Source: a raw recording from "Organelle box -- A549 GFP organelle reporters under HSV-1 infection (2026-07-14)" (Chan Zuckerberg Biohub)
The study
Live A549 human lung adenocarcinoma cells, each well carrying one GFP-tagged organelle marker, are filmed uninfected or infected with mCherry-tagged herpes simplex virus 1 (MOI 3) on a spinning-disk confocal. The collection allows organelles to be compared with and without infection.

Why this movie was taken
It is one field of the uninfected control, well B1; with this marker there are 16 control and 32 infected fields. Nobody chose it for what it shows. Top left: GFP-tagged NCLN, an endoplasmic reticulum marker, as a maximum projection that may not span the cells' whole depth. Top right: label-free phase, one plane. Bottom left: the virus's mCherry channel, one plane; no virus was added to this well. Bottom right: Hoechst (DNA), one plane. Seven frames, 3 h apart, at 0 to 18 h after virus was added to the infected wells; 0.351 µm per pixel. Cells can move, divide or detach unseen between frames. Fluorescence is shown at fixed contrast with gamma 0.7, and the brightest parts can saturate. Bleaching, drift and focus are not corrected.

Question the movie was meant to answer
Without virus, what do the ER marker, cell shape, cell number and nuclei do over 18 h, as a baseline for the infected wells?

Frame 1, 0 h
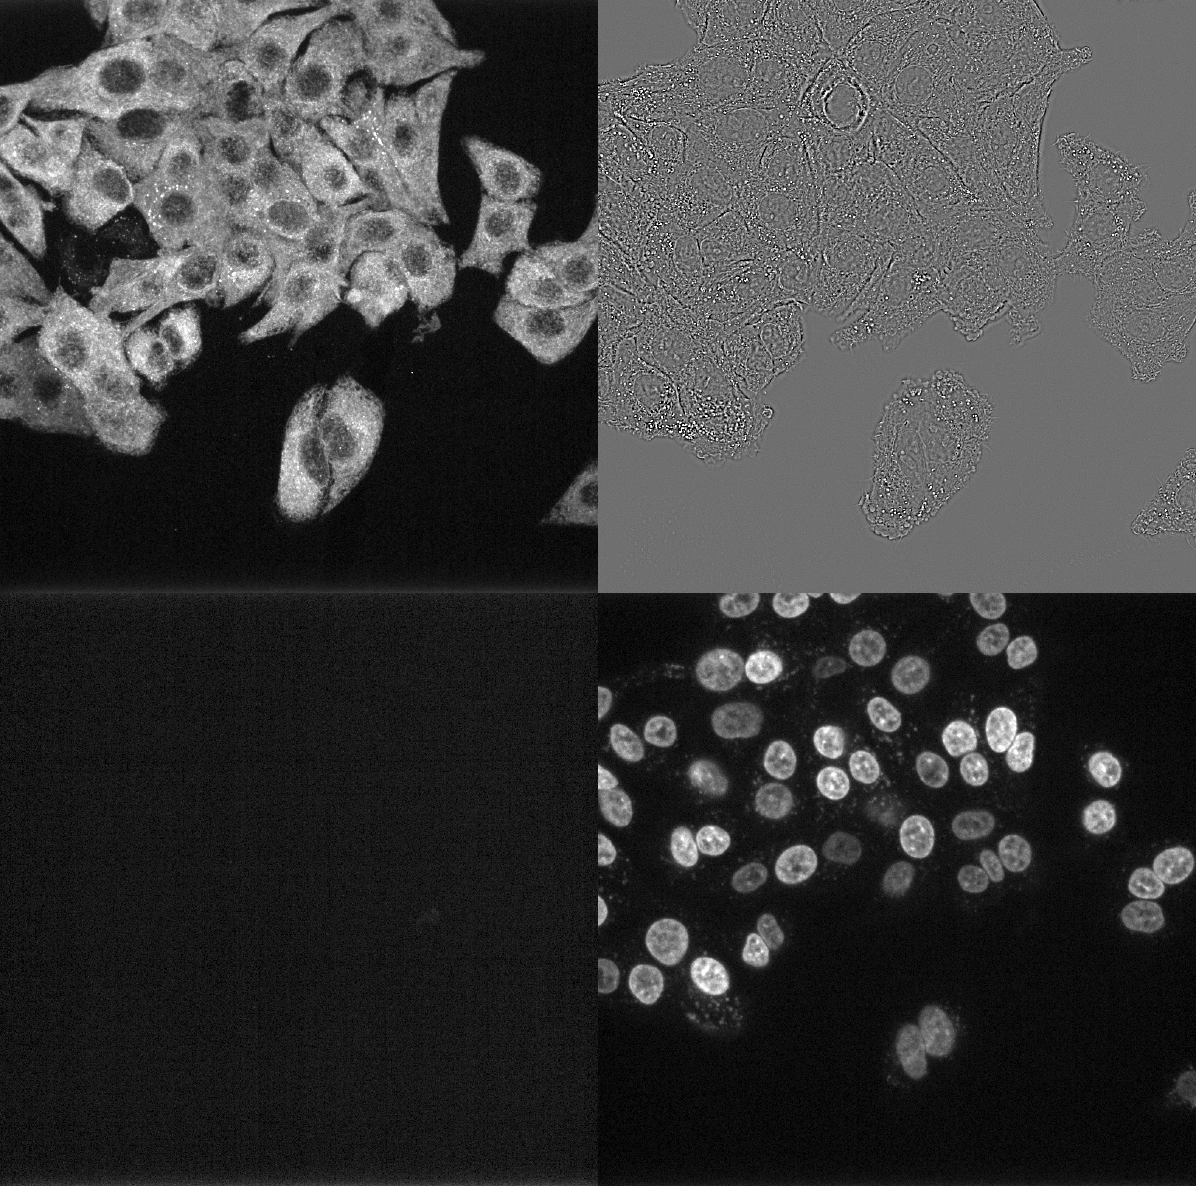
These A549 cells are lung adenocarcinoma cells that grow as a flat epithelial sheet, crawling into open space and dividing roughly once a day. GFP marks NCLN (nicalin), an ER membrane protein that in other work belongs to a translocon-associated complex for making multipass membrane proteins (PMC7505659). It therefore reports the ER, the factory that HSV-1 would exploit for its glycoproteins. This uninfected well shows how much ER, cell shape and cell number change without virus.

At the start the cells look healthy and well spread, forming an island with free, pointed or ruffled margins, plus a separate pair and a few outliers on bare substrate. NCLN fills the cytoplasm, leaves the nuclei dark and outlines some of them, as expected because the nuclear envelope is continuous with the ER. A few cells also carry bright puncta of unknown nature. One dark patch in the island holds two nuclei, with only about a sixth of the usual NCLN around them, so it is two weakly expressing cells or one binucleate cell. The roughly 57 nuclei, counting those cut by the frame edge, are mostly smooth interphase ovals with textured chromatin. Close-set nuclei in small neighbouring cells may be recent sisters. In the upper island, a round phase outline encloses a space with little NCLN and no DNA, beside a faint nucleus. It is more likely a vacuole or fluid-filled space than a cell entering mitosis. The mCherry channel is essentially empty, with only a faint patch over a cell fragment, probably autofluorescence.

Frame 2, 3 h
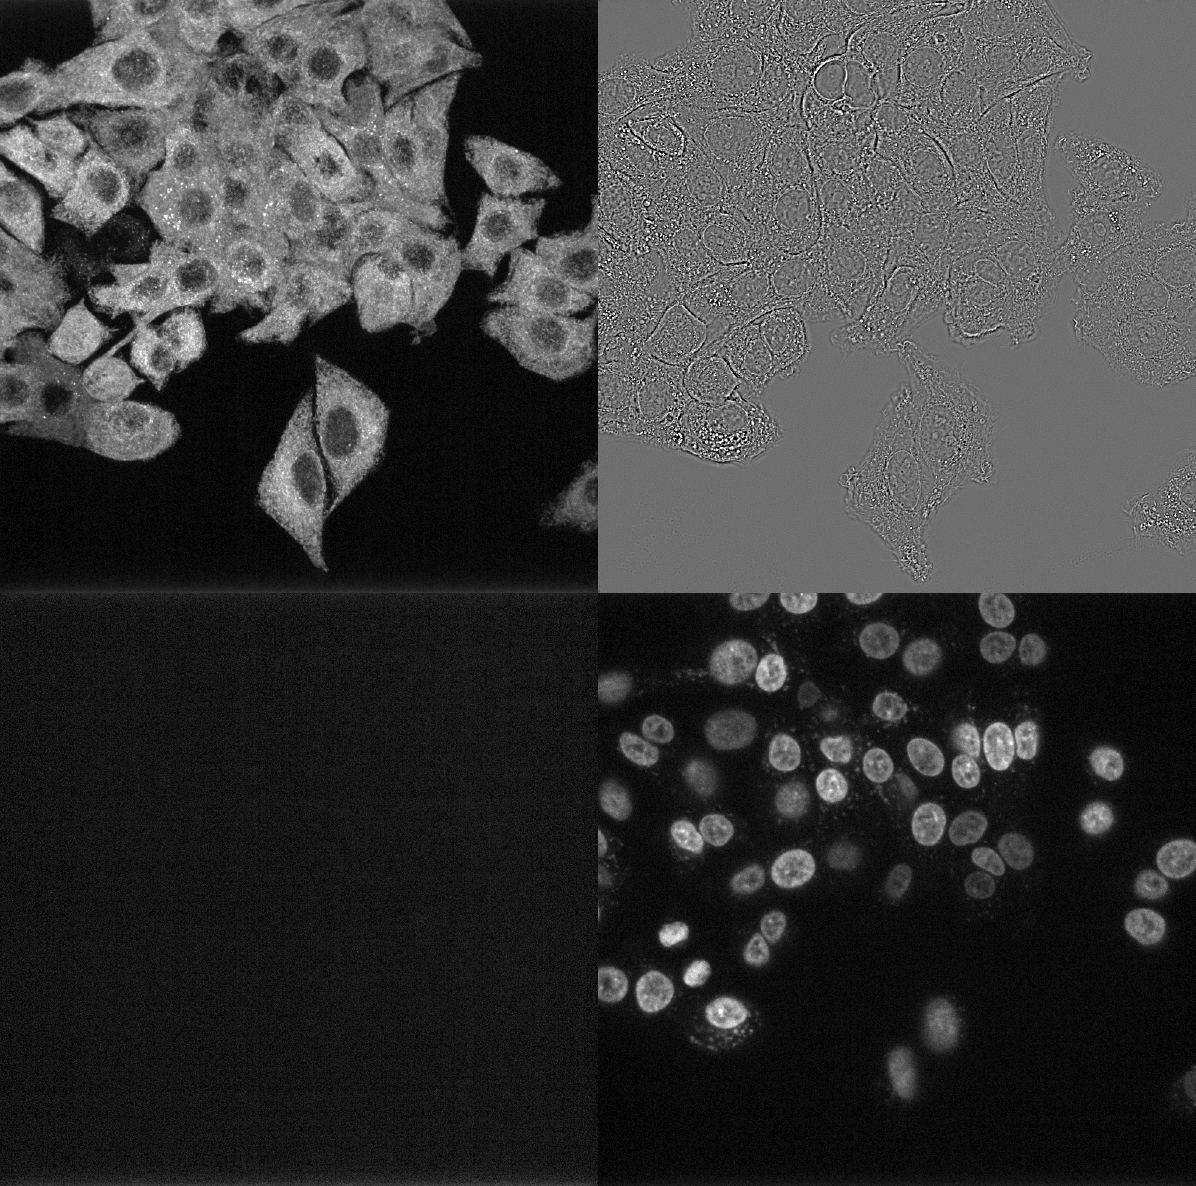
The sheet is proliferating: at its lower-left edge, one cell has probably divided since 0 h. A large interphase nucleus there has been replaced by two small, bright, compact DNA masses, each in its own small cell. Their still-condensed chromatin suggests late telophase or very early G1, so mitosis fell between frames. NCLN fills both presumed daughters, as expected if each inherits part of the ER network rather than building it anew.

The isolated pair has stretched into spindle-like shapes, with its nuclei moving apart as the cells slide along their shared border. One tip now reaches the island margin, showing how active migration can close gaps without new cells. The round space in the upper island has become two or three large, adjoining NCLN-poor areas, with only two small, faint nuclei beside them. That argues against mitosis and suggests vacuolation or one cell engulfing another, though one plane cannot settle it.

Elsewhere, NCLN stays cytoplasmic, and the weakly labelled patch remains dim. The faint mCherry patch has faded to a trace.

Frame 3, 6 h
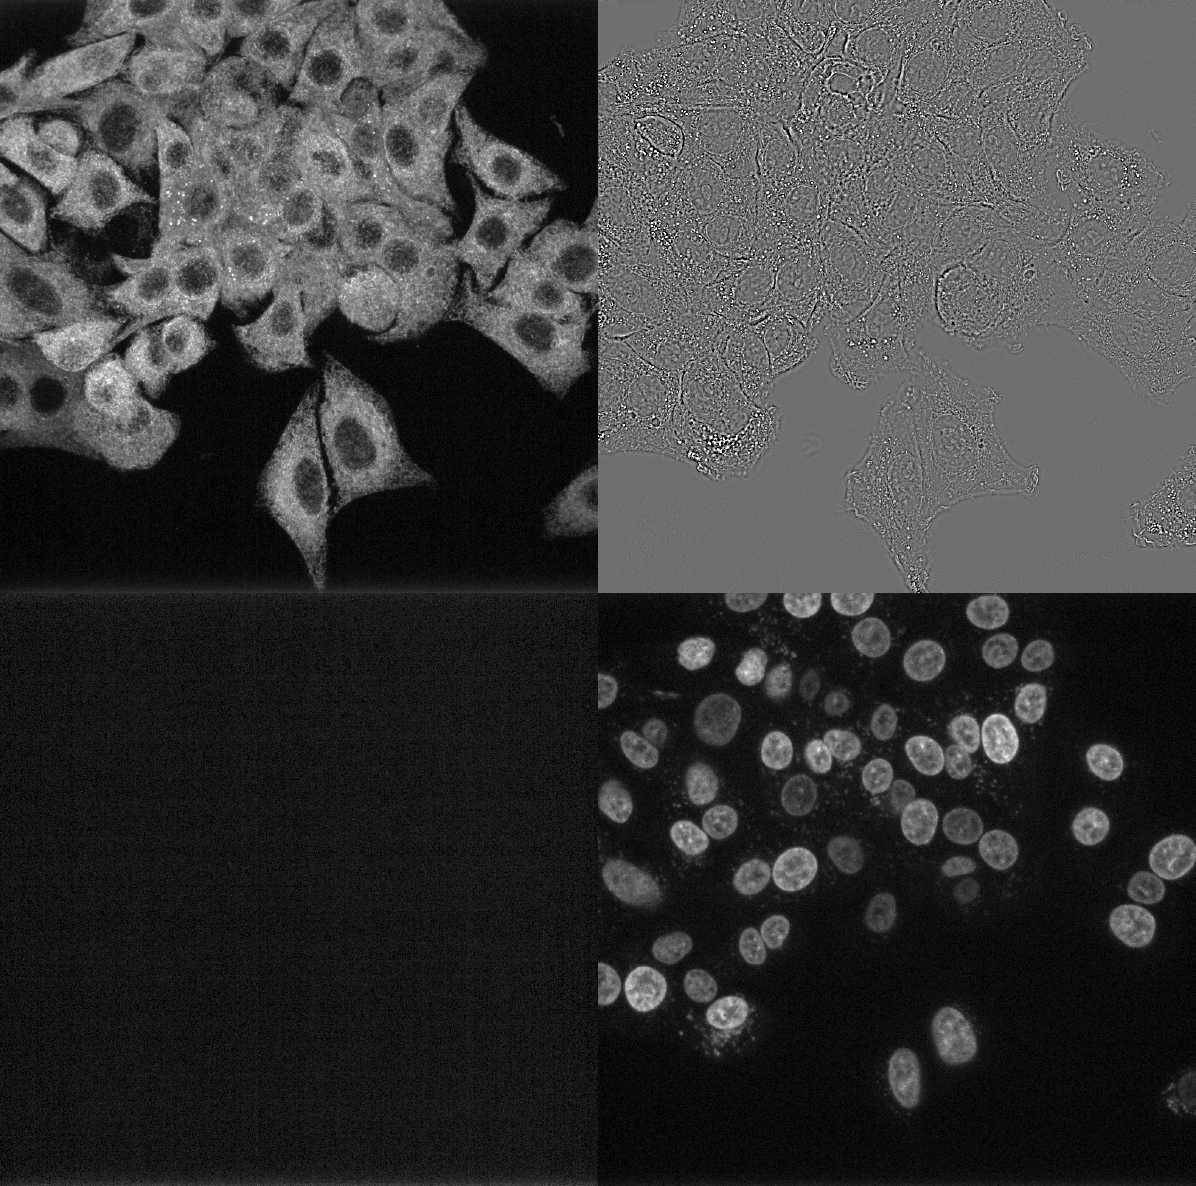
The presumed daughter cells at the lower-left edge have moved into interphase, supporting the earlier reading of a division: their compact DNA has become larger, dimmer, textured ovals, as chromatin decondenses in G1. Their re-spreading is uneven. One has flattened into a pointed cell, while its sister remains round and NCLN-bright, probably because the same ER is packed into a thicker cell under this projection.

A second cell, at the island's upper left, has probably divided unseen. At 3 h two nuclei lay close together there, one very large (about 200 µm²). Now there are three, none above about 130 µm², and a new cleft in the NCLN signal separates a long cell from a compact one.

Migration is tightening the patchy layer. The isolated pair stays together, but one cell has pushed out a new pointed protrusion and its partner's tail has lengthened. NCLN thins toward these tips, consistent with thin cytoplasm. A cell from the right-hand group now reaches toward the island.

In the vacuolated island cell, the large round spaces have shrunk to an irregular outline and NCLN covers much of the area; vacuole collapse or disposal of an engulfed cell could explain this. A domed cell at the lower margin shows no condensed chromosomes, so mitosis is unproven. mCherry stays empty.

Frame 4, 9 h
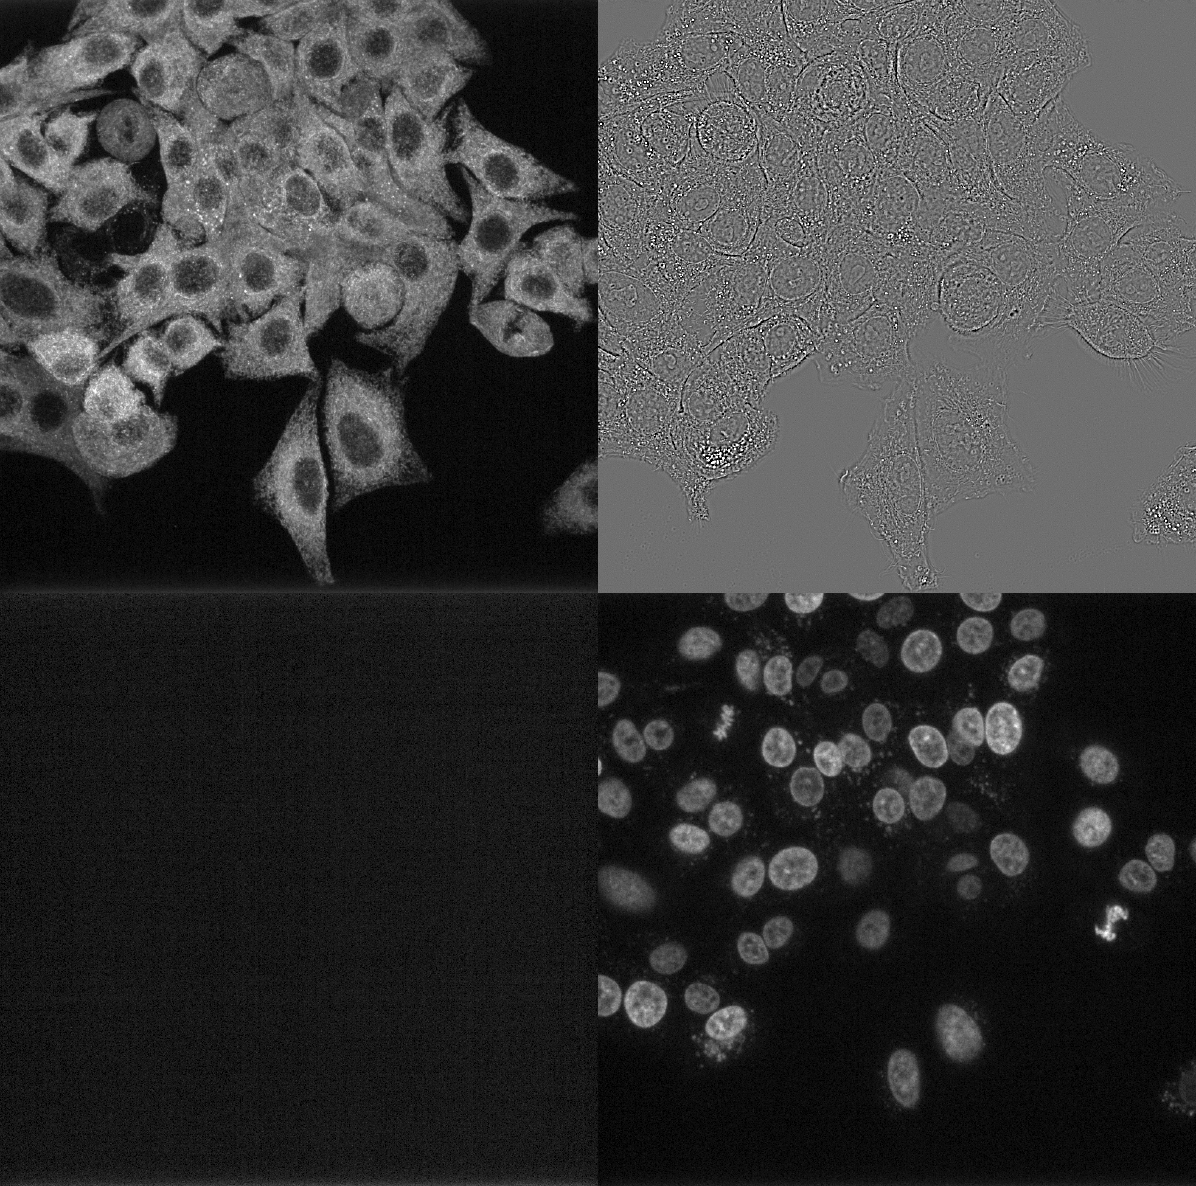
Two cells have entered mitosis, so this control well is still cycling. On the right, a broadly spread cell has rounded up, leaving fine retraction fibres on the substrate. Its textured nucleus has become bright, irregular condensed chromosomes, suggesting prometaphase or imperfectly aligned metaphase. Near the island's left side, the cell with a large, dim nucleus at 6 h has become a sphere with a ragged chromosome plate, probably late prometaphase or metaphase. In both, NCLN surrounds the chromosomes but is excluded from them. This fits the ER being retained but cleared from the spindle region after nuclear envelope breakdown, as known from other work.

The domed cell at the lower margin stays round with only a small, dim nucleus in this plane, making mitosis less likely. NCLN now fills the formerly vacuolated cell, suggesting resolution of those spaces.

Migration continues: the pair's larger cell broadens toward an extending island cell, while a thin protrusion emerges at the lower-left edge. mCherry stays empty, so this rounding is a normal baseline event rather than a viral effect.

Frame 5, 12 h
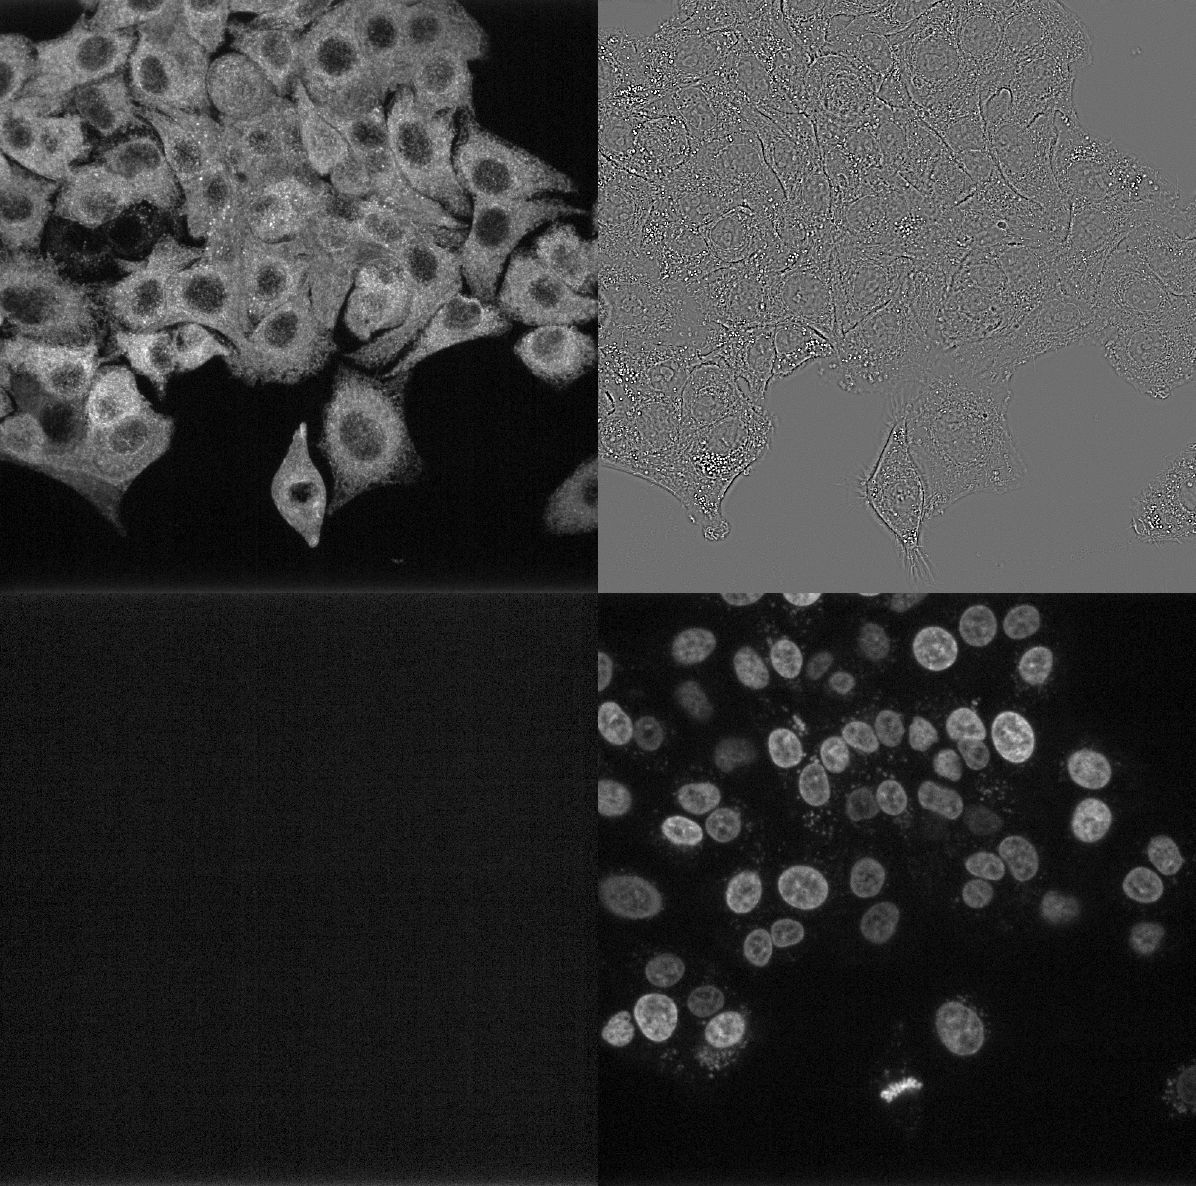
Both cells caught in mitosis at 9 h have apparently completed division. At each site, the condensed chromosomes have been replaced by two dimmer, rounded nuclei in neighbouring cells. NCLN again surrounds dark nuclear areas, consistent with nuclear envelopes re-forming from ER membrane. The right-hand daughters have moved well apart: one stretches along the island margin, while the other remains compact, repeating the uneven re-spreading seen earlier.

A third cell, near the island's centre, probably divided entirely between frames. Its single large nucleus (about 175 µm²) has given way to two of about 70–90 µm², in a teardrop-shaped cell and a rounded neighbour. Their Hoechst signals add up to roughly that of the old nucleus.

The smaller cell of the isolated pair has now entered mitosis. It has withdrawn from the island and its partner, leaving retraction fibres at its lower tip, but remains spindle-shaped rather than fully round. Its chromosomes form a compact, ragged plate, suggesting late prometaphase or metaphase. The plate lies across the cell's long axis, so division would probably separate daughters along it. NCLN is concentrated in the shrunken cytoplasm and excluded from the chromosome region.

The domed cell has become irregular without showing condensed chromosomes. mCherry stays empty, so this contraction also belongs to the baseline.

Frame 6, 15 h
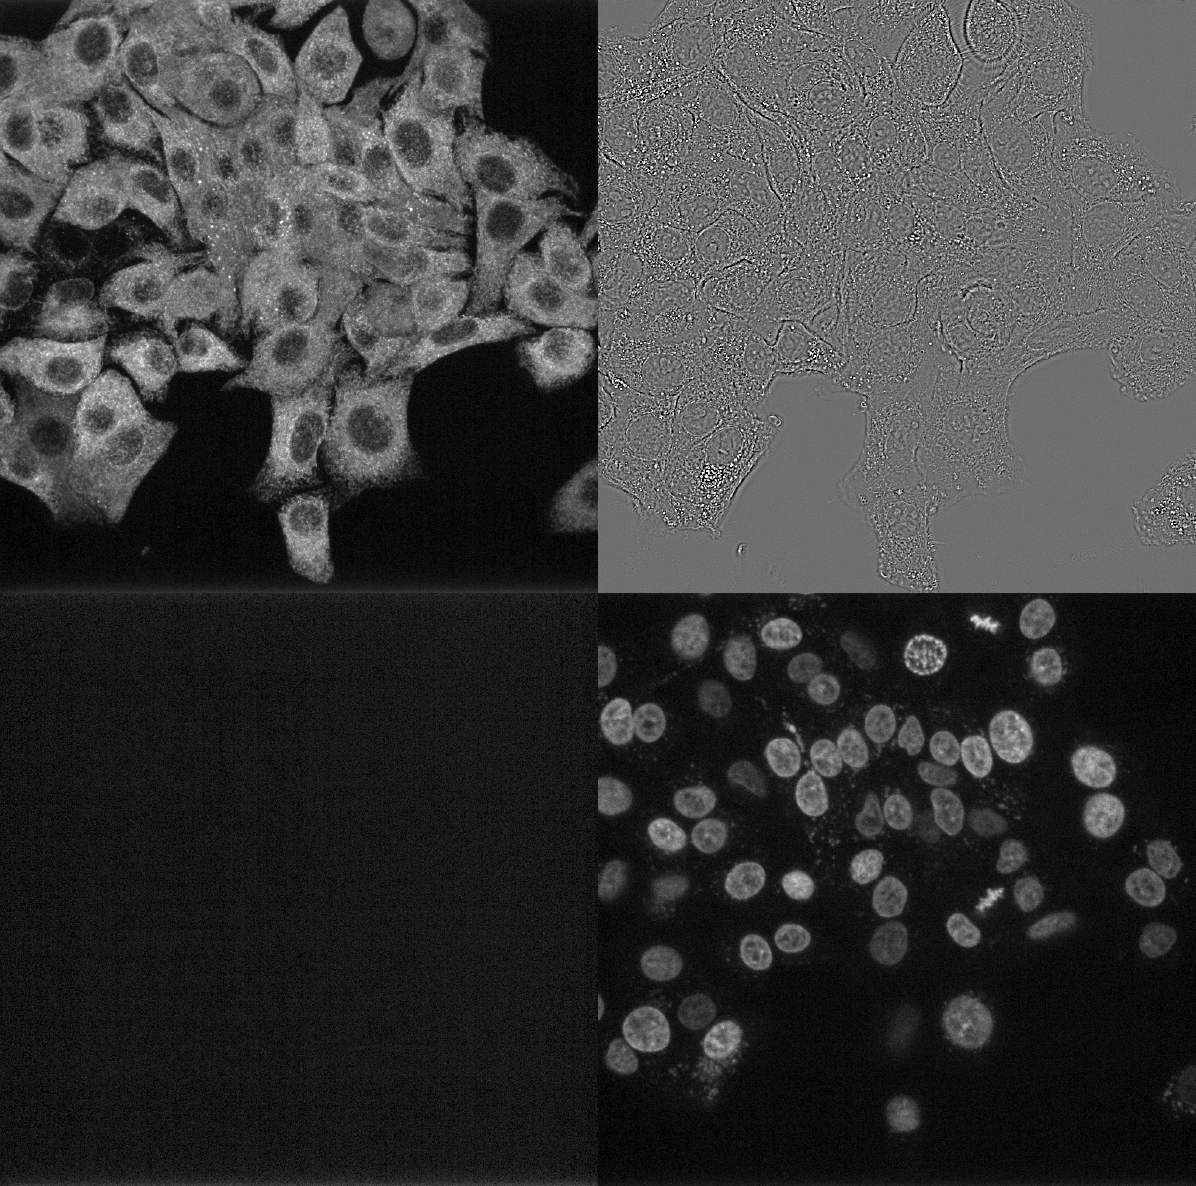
The isolated mitotic cell has divided, and its two daughters lie along its former long axis, as the plate orientation at 12 h predicted. One has spread between its old partner and the island, bridging the gap, while the other trails as a short column. NCLN again surrounds a dark interphase nucleus in each; the upper one's DNA is faint, probably because it lies outside the Hoechst plane.

More cells have entered mitosis. Near the island's top, one has rounded up around a metaphase plate, and its neighbour has drawn in around coarse, condensed chromatin still confined to a round outline, suggesting prophase. A third plate sits in a rounded cell within or beside the domed cell at the lower margin; crowded nuclei leave its parentage open.

Two divisions probably fell between frames. Left of centre, a large nucleus (about 230 µm²) has given way to a small bright one; its likely sister, of similar size and brightness, lies about 25 µm away in the island. At the left edge, an even larger, dim nucleus (about 270 µm²) has been replaced by two of roughly 110–120 µm² in separate, NCLN-outlined cells. The formerly vacuolated cell is not dividing: its round NCLN outline holds an interphase nucleus, with a second overlapping nucleus at its border. mCherry stays empty, and the poorly labelled area stays dim.

